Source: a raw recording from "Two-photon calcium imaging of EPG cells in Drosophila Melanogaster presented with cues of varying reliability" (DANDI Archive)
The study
The authors image EPG head-direction (compass) neurons in head-fixed Drosophila walking on an air-supported ball, and ask how cue reliability shapes the head-direction signal and how cues are combined and learned.

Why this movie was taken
It is one of many recordings, not chosen for its content; the collection covers flies given visual and/or wind cues. Here a bright stripe rotates around an adult female (fly 64, 60D05/GCaMP7f) in open loop, independent of her turns; its speed, direction and position are not in the file. GCaMP7f in EPG neurons brightens with calcium. The protocerebral bridge, a row of glomeruli in which each half maps the full circle of directions, runs across the frame. Top: fluorescence, mean of 12 planes. Bottom: rise above each pixel's 20th percentile in the clip, more smoothed; leftover brain movement also shows there. 138 frames, 0 to 29.88 s, about 0.22 s apart, two volumes averaged per frame; depth is lost. In-plane motion was corrected; bleaching was not. No scale; the view may be rotated or mirrored. Cumulative ball heading, listed to 27 s: 0, -35, -6, 26, 38 degrees at 0-4 s; 40-42 at 5-12 s; then 47 at 13 s, with some reversals, to 286 at 27 s.

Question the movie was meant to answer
Where along the bridge is EPG activity over time, and does it change in position or strength while the stripe rotates and the fly turns or stays still?

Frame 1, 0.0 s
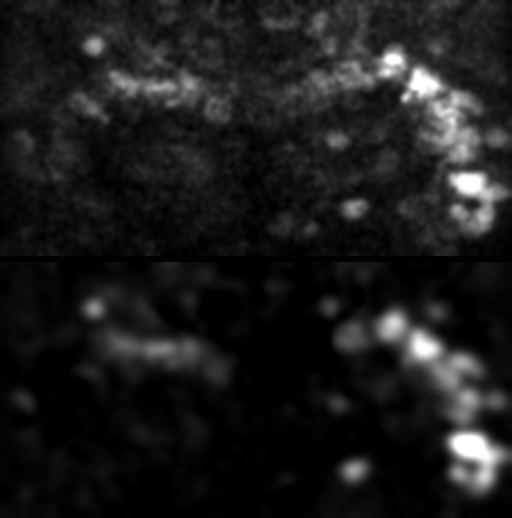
EPG neurons form the fly's compass. Each takes input in one wedge of the ellipsoid body, a ring, and sends an axon to a glomerulus of the protocerebral bridge. In other work, recurrent excitation through partner neurons plus broad inhibition holds activity to a single bump on the ring, which appears once in each half of the bridge. Turning signals shift the bump, while visual ring neurons tie it to landmarks through plastic inhibitory synapses. Here the stripe moves independently of the fly's turns, so the two inputs can disagree, and the question is which one the bump follows and whether it stays strong.

At the start, EPG axons are already active in both halves. In one half, calcium is high in two neighbouring glomeruli on the shoulder of the bridge, with a weaker tail down the outer arm. The other half carries a fainter band over its middle and inner part. This fits a paired bump, but the inequality may reflect expression or depth rather than stronger firing. Round spots off the bridge, and the bright cluster at the end of the outer arm with its dark-centred ring, are probably cell bodies, whose nuclei exclude GCaMP. A single frame cannot show which cue sets this position.

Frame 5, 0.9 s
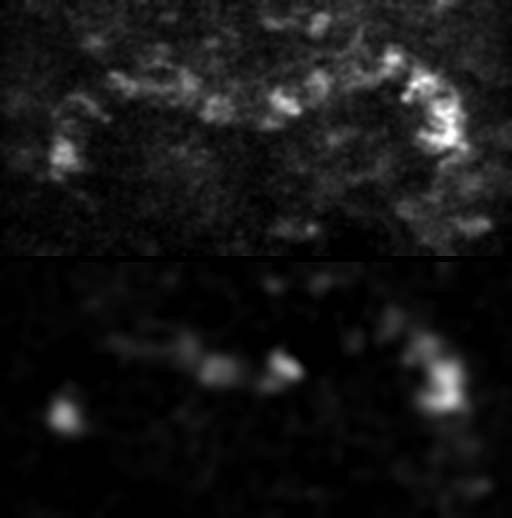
The EPG bump is moving around the compass, and its passage across the seam of the map reveals the ring behind the row. In the half with the stronger signal, peak calcium passes from the shoulder to the outer arm; in the other half, it passes from the middle toward the midline. Both copies thus travel the same way along the bridge. From 0.7 s, the opposite end of each half lights up, clearly so by 0.9 s. Those end glomeruli represent neighbouring directions, so this is one bump straddling the seam, not new bumps. Calcium in the glomeruli left behind fades gradually, partly through slow GCaMP clearance.

The ball heading changes by about 35 degrees in this first second, so turning signals could drive the shift, but the unlisted stripe motion could too.

A correction: the outer cluster and round spots vanished together by 0.2 s, so the first frame probably sampled a different depth; part of its outer tail may not be bridge activity.

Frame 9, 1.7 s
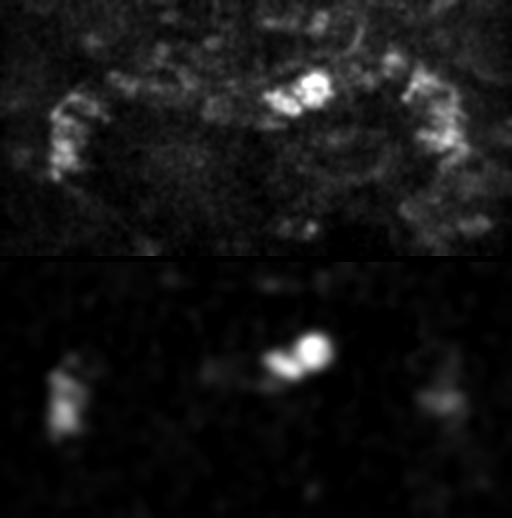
The EPG bump completes its crossing of the map's seam and continues the same way round the compass. In the half that began brighter, calcium drains from the outer arm while the glomerulus beside the midline rises, followed from 1.3 s by the next one outward, which is the stronger of the two by 1.7 s. In the other half, the inner glomeruli dim and activity spreads from the arm's tip up toward the shoulder. This matched handover fits one bump passed between neighbouring wedges, the old position probably silenced by shared inhibition and its fading light prolonged by GCaMP decay.

The listed heading swings back from -35 to -6 degrees between 1 and 2 s, yet the bump does not reverse. That weakens turning as the sole driver and makes the stripe a plausible one, though calcium lag and one-second heading samples leave room for doubt. The shift slows after 1.5 s. The midline pair is especially bright, but only in one half, so expression or axon density may contribute.

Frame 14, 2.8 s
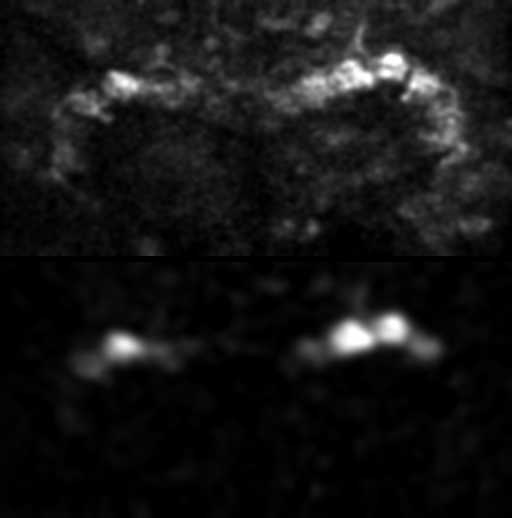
The EPG bump loses its focus for a moment, then re-forms further round the compass. From 1.7 to 2.0 s the midline pair dims while the outer arm of the same half, left behind earlier, rises again. At 2.2 s weak calcium spans most of the bridge. By 2.4 s it is concentrated in two glomeruli near the shoulder, about two places outward from the midline pair, and in the matching shoulder of the other half. It then stays there to 2.8 s, at full strength.

The spread probably reflects competing positions before shared inhibition and local excitation pick a winner, so this may be a jump. A fast sweep blurred by frame averaging and slow GCaMP decay could also contribute, and the rising outer arm makes the route uncertain.

Two glomeruli represent roughly 90 degrees, but listed heading changes only 32 between 2 and 3 s. This strengthens the case for the stripe, though its position is unlisted.

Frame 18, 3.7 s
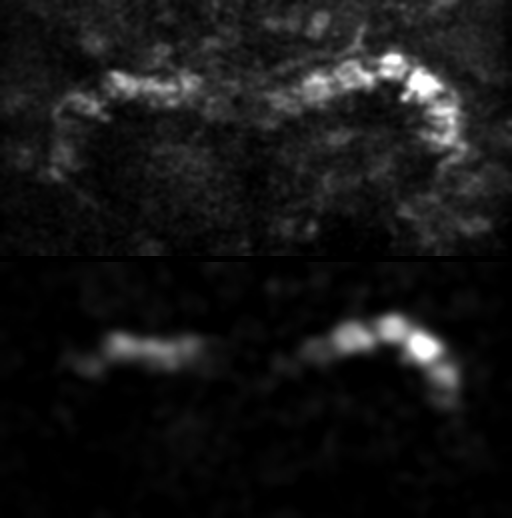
The EPG bump resumes smooth travel in the same direction round the compass. In the stronger half, the leading glomerulus at the start of the outer arm rises from weak at 2.8 s to match the shoulder by 3.3 s and leads by 3.5 s, as the innermost of the active glomeruli fades and the next one out begins to fill. In the other half, activity spreads from the shoulder toward the midline.

This is about one glomerulus, roughly 45 degrees, in half a second, while listed heading rises only 12 degrees between 3 and 4 s. The bump has also come back to about its starting shoulder, apparently a full lap, with a net heading change near 26 degrees by 3 s. Turning cannot easily explain that; probably stripe-driven ring neurons shift the inhibition that positions the bump.

By 3.7 s the bump is broader and less peaked, with its trailing edge slightly recovering, perhaps from weaker competition, though one frame is thin evidence.

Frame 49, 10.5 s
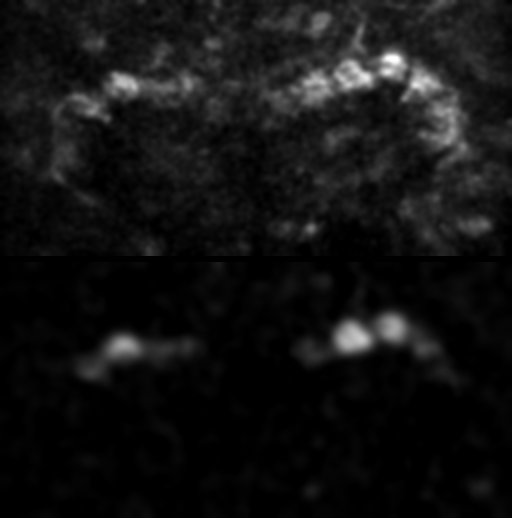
The EPG bump keeps circling the compass while the fly holds her heading, which is the clearest evidence yet that turning does not drive it. Listed heading stays at 40-42 degrees from 5 s on, yet the bump makes almost two laps after 3.7 s. It crosses the seam by 4.4 s, holds the midline pair to 5.7 s and reaches the shoulder near 6 s; between 6.8 and 10.5 s it passes again through the outer arm, the seam and the midline pair to the shoulder, with matched movement in the other half. The midline pair lights at 4.3 and 8.2 s and the shoulder at 5.9 and 9.8 s, so a lap takes about 3.9 s, probably paced by the stripe through visual ring neurons.

Bump strength changes within the lap. Calcium is weak and spread across both halves near 4.1 s and more so at 7.6-8.1 s, just before the bump crosses the seam, then strong and compact in the midline pair by 5.2 and 9.2 s. Visual drive may weaken at some stripe positions, perhaps behind the fly, or its learned synapses may be uneven.

The breadth at 3.7 s recurs at 7.2 s, so it probably belongs to that position. The outer arm also brightens faintly from dark as the bump leaves the midline pair, at 5.9 and 9.6-9.8 s, as at 2.0 s, which likewise suggests a recurring transition.

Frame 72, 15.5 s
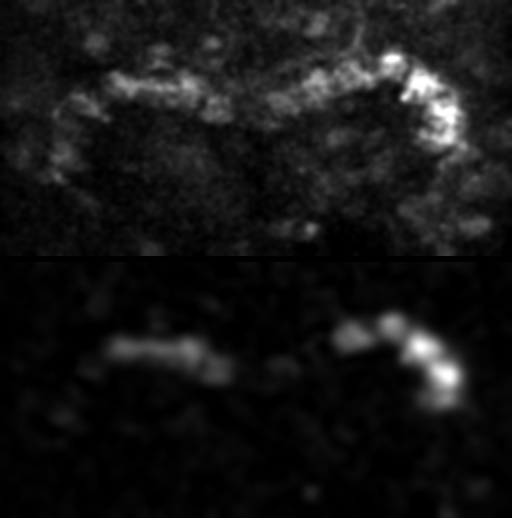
The stripe probably still drives the EPG bump round the compass in the same direction, and the bump grows stronger as the fly begins to turn. It passes from the outer arm across the seam by 12.6 s, while heading is nearly still, and reaches the shoulder at 14.2 s in almost the 10.5 s pattern. A lap thus still takes about 3.7 s.

At 13.5 s the bump weakens and spreads again, and the outer arm, nearly dark at 12.6-13.1 s, relights along with faint inner glomeruli in the other half. Slow GCaMP decay cannot explain a rise from dark, so EPGs behind the bump really reactivate. Recurrence at this phase suggests that the stripe there anchors the bump poorly or supports two competing directions.

At the matched position of 14.2 s the shoulder is already about a third brighter than at 10.5 s in both halves, and it and the early outer arm brighten further to 15.0 s, so position alone does not explain the gain. In other work EPG bump amplitude rises with rotational speed, as does the activity of dopamine neurons that innervate the compass (PMC9729112). Movement is therefore a plausible cause here, though this is only one lap.

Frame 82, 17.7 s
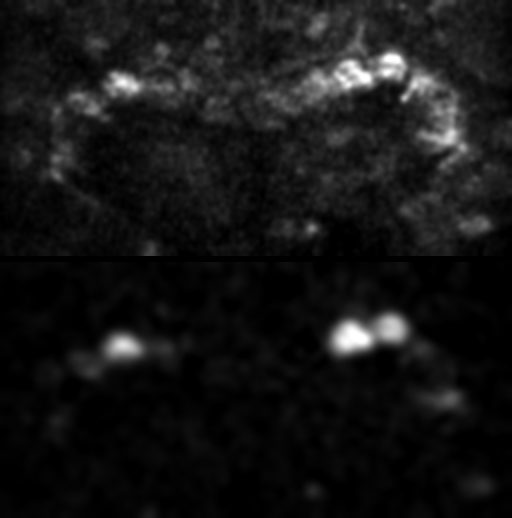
The EPG bump again sticks at one compass direction and then jumps, and both halves of the bridge now support real competition between directions. Calcium leaves the outer arm by 16.1-16.4 s and settles in the midline pair, strongest at 16.6-17.0 s, while the other half holds the matching tip of its arm. At 17.2 s the pair dims as the outer arm, dark until 16.8 s, relights, and a faint inner glomerulus rises in the other half. These two places were active together earlier in the lap, so they probably carry one competing direction, which is briefly at least as strong as the established bump. By 17.7 s inhibition has apparently favoured neither: a compact bump occupies the next two glomeruli outward, matched in the other half, while the outer arm keeps a weak remnant.

The shoulder returns about 3.7 s after the previous lap, so lap time barely changes although listed heading climbs from 38 degrees at 15 s to 100 at 17 s and 139 at 18 s. That turn, added to the bump's own motion, should have shifted the lap by over half a second. This fits a stripe turning at constant speed, with visual input outweighing self-motion.

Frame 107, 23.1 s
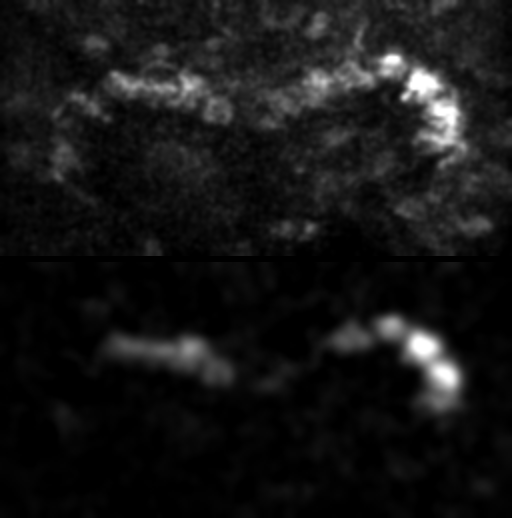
The EPG compass keeps the same regime, with its bump still circling once every 3.8 s or so, from the outer arm at 19.4 s to almost the same pattern at 23.1 s. The fly holds her heading at 138-140 degrees from 18 to 20 s, then turns to 202 at 21 s and 245 at 23 s. If that turn of just over 100 degrees were fully added to the stripe's motion, the lap should shift by about a second. It does not, which strengthens the case for visual dominance.

The bump's travel stays uneven. It crosses the seam by 19.8 s and dwells on the midline pair to 20.7 s. Then the pair collapses while the outer arm, nearly dark until then, lights up, and by 21.2 s this arm is the strongest site in its half, with the matching inner glomerulus brightest so far in the other. The calcium peak has briefly stepped back to a direction the bump left more than a second earlier. At 21.4 s the shoulder is lit as well, and it wins by 21.6-21.8 s. A return at this same phase, lap after lap, suggests a place where the visual input anchors the bump less firmly rather than random drift; this one is larger than those before and starts as she resumes turning, so self-motion may feed the competitor.

At 23.1 s the trailing shoulder is brighter than at 19.4 s, but a small phase difference could explain that.

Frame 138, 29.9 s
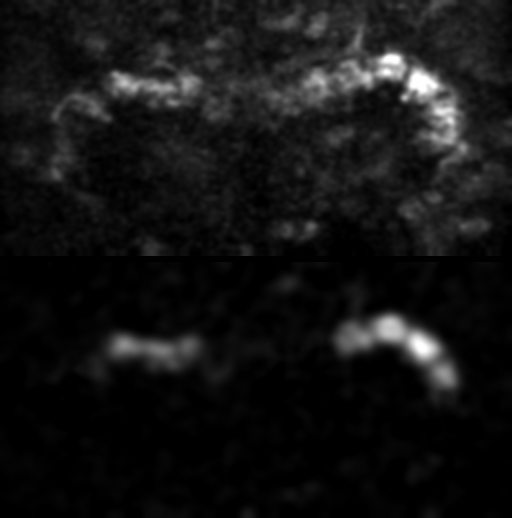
The EPG bump ends the clip still circling at its old pace, with the shoulder pattern of 26.2 s returning by 29.9 s. Listed heading drifts from 245 degrees at 23 s to 286 at 27 s without clearly changing the lap, so visual drive remains the best explanation.

Travel within the lap is uneven. At 24.9 s the midline pair fades while the end of the outer arm lights from dark, with an inner partner in the other half, and the shoulder has taken over by 25.3 s. Near 26.4 s the leading glomeruli dim and the trailing ones brighten in both halves, so the bump slips back slightly before moving on.

The bump crosses the seam between 27.0 and 27.5 s, then dwells on the midline pair until about 28.6 s, compact and strong in both halves. This time it spreads to the next glomerulus outward without collapsing, and holds it from 28.8 to 29.4 s while the end of the outer arm, nearly opposite on the compass, relights, with only a faint partner in the other half. By 29.9 s the directions between the two have filled in, and the peak has moved about two glomeruli in half a second, roughly twice the average pace. Perhaps the stripe here excites two directions that merge.

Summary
EPG neurons keep a compass bump, copied once in each half of the bridge, and through this movie it probably follows the stripe. Local excitation and shared inhibition, known from other work, would keep it compact while visual ring neurons move it. Its net travel is one way, from the shoulder to the outer arm, across the map's seam to the midline glomeruli (1.7 s) and back to the shoulder. The shoulder lights near 2.1, 5.9, 9.8, 13.6, 17.4, 21.3, 25.0 and 28.7 s, one lap every 3.6-3.9 s (mean 3.8 s, about 95 degrees per second).

Laps continue from 5 to 12 s, while heading stays at 40-42 degrees, and keep their timing during the turning from 13 to 27 s. Within each lap the bump moves unevenly. It takes 1.5-1.7 s to pass from the midline pair to the shoulder, about 90 degrees that the average pace would cover in 0.95 s. At that handover the outer arm relights on every lap, and at 13.5, 17.2, 21.2 and 24.9 s it briefly becomes the brightest site in its half.

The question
The movie answers the position question clearly. EPG activity circles the whole bridge about eight times, with matched movement in both halves (1.7, 10.5, 17.7, 29.9 s), whether or not the listed heading changes. Turning cannot be the main driver: the bump circles during stillness, and the lap from 17.4 to 21.3 s, with roughly 90 degrees of turning, takes 3.9 s, the same as the still lap from 5.9 to 9.8 s.

The stripe is the likely driver, but its position is not in the file, so the match is inferred. Activity in three other flies on the same kind of trial also tends to repeat about every 3.7 s, despite different turning, which points to a shared external pace. Control need not be complete, because in one of those flies the bump repeatedly reverses.

Strength also changes. It varies within each lap, weakest around the spread phases and handovers. Averaged over whole laps, which removes position, bridge calcium in both halves is about a fifth to a quarter lower in the two laps with least turning (5.9 to 13.6 s) than in the three turning laps that follow. Bleaching cannot explain the recovery. Other work found higher EPG bump amplitude at higher rotational speed (PMC9729112), but this is one fly and few laps, and forward walking is not listed.

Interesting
1. EPGs well behind the bump reactivate at the same lap phase on all eight laps (2.0, 5.9, 9.8, 13.5, 17.2, 21.2, 24.9, 29.0 s), each time with at least a faint partner in the other half. The return is weakest in the two laps where she is still at that moment (5.9 and 9.8 s) and strongest at 21.2 s, just after a 62-degree turn. The stripe there may anchor poorly, for example where it is behind the fly, leaving self-motion or a second learned direction to compete. I am sure it recurs, but unsure why. In another recording of this fly, where the bump passes the same glomeruli several times more slowly, the outer arm stays dark, so a permanently weak spot in the map is less likely. Reversing the stripe, changing its speed and start, and imaging ring neurons with stripe position logged would separate these.

2. Bump strength falls during stillness and recovers with turning. Movement or arousal may raise bump gain, perhaps through the dopamine neurons whose activity scales with rotational speed (PMC9729112). Confidence is moderate: the fall holds at matched lap positions, and bridge signal is also higher while turning in this fly's other recording and in two other flies, though not in a third that was rarely still. Many laps with ball speed logged, with and without those dopamine neurons silenced, would test it.

3. The visual anchor shows no obvious weakening despite 30 s of conflict with self-motion, and bleaching could not create that stability. Ring-neuron synapses may change slowly, or vision may simply dominate. Confidence is moderate. Dimming the stripe, lengthening the conflict and then testing in darkness would distinguish them.

